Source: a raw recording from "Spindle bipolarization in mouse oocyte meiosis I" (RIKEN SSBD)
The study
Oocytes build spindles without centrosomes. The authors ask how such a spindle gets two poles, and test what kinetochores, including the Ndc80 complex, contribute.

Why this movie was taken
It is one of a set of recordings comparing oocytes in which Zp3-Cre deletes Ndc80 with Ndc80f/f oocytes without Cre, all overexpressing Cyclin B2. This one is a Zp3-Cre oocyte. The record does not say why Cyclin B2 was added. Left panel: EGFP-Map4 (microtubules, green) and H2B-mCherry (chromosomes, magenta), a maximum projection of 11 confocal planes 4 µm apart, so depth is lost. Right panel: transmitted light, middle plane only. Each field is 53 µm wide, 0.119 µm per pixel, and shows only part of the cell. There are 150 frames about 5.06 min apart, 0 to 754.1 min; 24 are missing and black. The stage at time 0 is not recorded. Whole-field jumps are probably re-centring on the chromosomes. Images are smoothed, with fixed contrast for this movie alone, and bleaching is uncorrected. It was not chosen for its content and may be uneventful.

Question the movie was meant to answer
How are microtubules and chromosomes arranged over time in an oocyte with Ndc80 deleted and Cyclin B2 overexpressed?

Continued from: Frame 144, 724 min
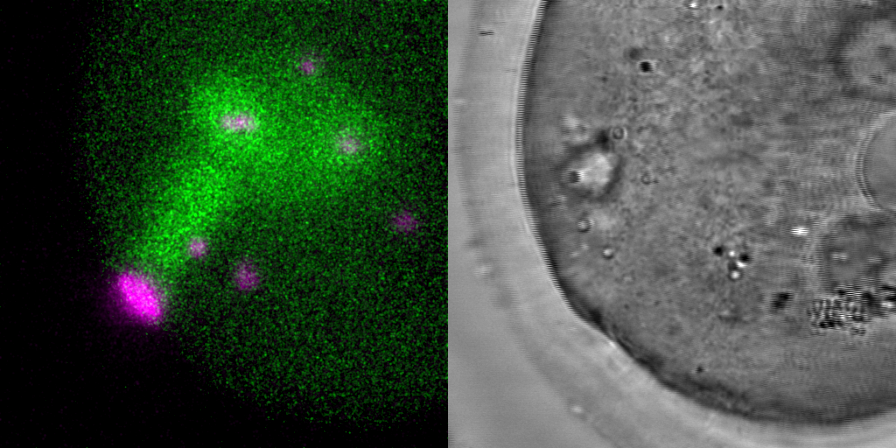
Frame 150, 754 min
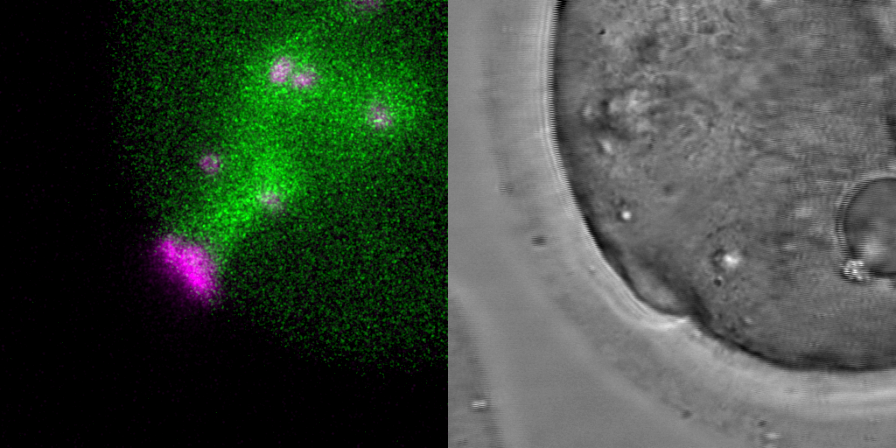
The oocyte ends the recording without a bipolar spindle, and its microtubule bundle changes which chromosomes it overlaps. One small group lies within the EGFP-Map4 bundle at 729–734 min, then is outside it by 749 min. Another, outside through 739 min, coincides with the bundle by 749 min, where the dense Map4 now bends toward it. The two groups move together, staying roughly 8–10 µm apart, so oocyte roll with overlap in depth could explain much of the exchange. Lateral, impermanent contacts, plausible without Ndc80, are an alternative. The head cluster resolves into two pieces about 3 µm apart, with nothing to suggest anaphase.

The cortical H2B mass elongates along the cell edge. A surface notch appears beside it at 734 min, and by 749 min the mass coincides with a lens-shaped body next to the notch. This could be a small polar body, but a chromatin-filled cortical bulge fits as well: in mouse eggs chromatin alone can induce an actomyosin cap (PMC3179692). I saw no extrusion, and its H2B signal does not rise after 724 min.

After 12.5 h, the other chromosomes remain compact and scattered without a plate. A Cre-negative oocyte overexpressing Cyclin B2 holds a bipolar spindle with aligned chromosomes at 749 min, also without a polar body. So the long arrest may come from Cyclin B2, whereas the scatter and missing poles track with Ndc80 deletion, as far as one oocyte of each kind can show.

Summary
Mouse oocytes build spindles without centrioles: MTOCs and chromatin promote microtubule growth, and motors and crosslinkers normally sort the microtubules into two poles. Here the nucleolus disappears between 10 and 15 min as chromatin compacts, so nuclear envelope breakdown probably occurred around then. EGFP-Map4 foci close in and form a cap of microtubules by 30 min, and a distant focus travels in and merges at 56–71 min. Chromosomes leave this mass: two large clusters lie toward the cortex by 96 min, while the microtubules spread into a broad cloud. From 142 to 511 min chromosome groups repeatedly approach the cloud and leave it, partly through cell rotation and changes of depth; two leave in succession at 233–263 and 278–299 min. The microtubules gather into a three-armed mass by 557–607 min, tighten to 622 min, splay at 628 min and regroup as a thick bundle by 719 min, while one group is expelled at 628–658 min. At 754 min this bundle ends at a cortical H2B mass, with other chromosomes at its head and sides. Chromosomes remain compact, and I saw no plate, stable pair of poles or anaphase.

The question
The movie answers the descriptive question largely. Early microtubules form a one-sided cap (30 min), then a broad cloud with chromosomes mostly at its margin or outside (96, 177 and 299 min). Later they form a three-armed mass and a chromosome-capped bundle (607, 719 and 754 min). Chromosomes never align, and no stable bipolar spindle is visible. Projection, the cropped field, missing frames and shifting depth leave some chromosomes untracked, and a tilted axis could be missed.

The Cre-negative oocyte overexpressing Cyclin B2 gives the comparison. It keeps its chromosomes on a round microtubule ball until about 250 min, elongates from about 280 min, and by 370 min has a spindle twice as long as wide with chromosomes across the middle, which it holds to 749 min without a polar body. So chromosome scatter sets the Ndc80-deleted oocyte apart first, and missing bipolarity only after about 300 min. Excess Cyclin B2 alone is unlikely to explain either, though it may explain the long arrest in both. Depleting Hec1, the Ndc80 protein, has been reported to lower cyclin B2 in mouse oocytes and impair early spindle assembly (PMC3659288), so Cyclin B2 was probably added to test whether restoring it rescues the spindle; in this oocyte it did not. Weak attachment fits the scatter; loss of the crosslinker PRC1, which NDC80-NUF2 recruits to kinetochores to promote bipolarization (PMC12214816), fits the missing poles. With one oocyte of each kind and neither process labelled, the movie cannot show which acts.

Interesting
1. The cortical H2B mass lies beside a surface notch from 734 min and coincides with a lens-shaped body by 749 min. It could be a polar body formed without visible anaphase, or a bulge induced by cortical chromatin. Its H2B signal is at least that of the larger early cortical cluster, so gathered cortical chromosomes are likely. I am moderately sure of the structure, but unsure of its identity. Membrane and actin markers, with full-depth imaging, would test this.

2. Microtubules persist where little chromatin is seen, early outlying clusters gather no bright Map4 shell (96 min), and a cytoplasmic Map4 focus merges with the mass (56–71 min). MTOCs may sustain the mass more than chromatin does, although Map4 patches do appear beside outlying chromosomes later (430 min). My confidence is low to moderate, because chromosomes may lie out of view. Pericentrin imaging, with MTOC depletion or Ran inhibition, would separate the sources.

3. Chromosome groups move both ways at about 0.3–0.6 µm/min: outward at 233–299 and 628–658 min, the last beyond a Map4 streak, and inward at 445–466 and 673–719 min. Chromokinesin-like pushing and lateral, motor-driven transport might both survive Ndc80 loss, with nothing to fix the balance between them. My confidence is low to moderate, given motion in depth. Faster three-dimensional tracking with a kinetochore marker, with and without dynein or chromokinesin inhibition, would test it.

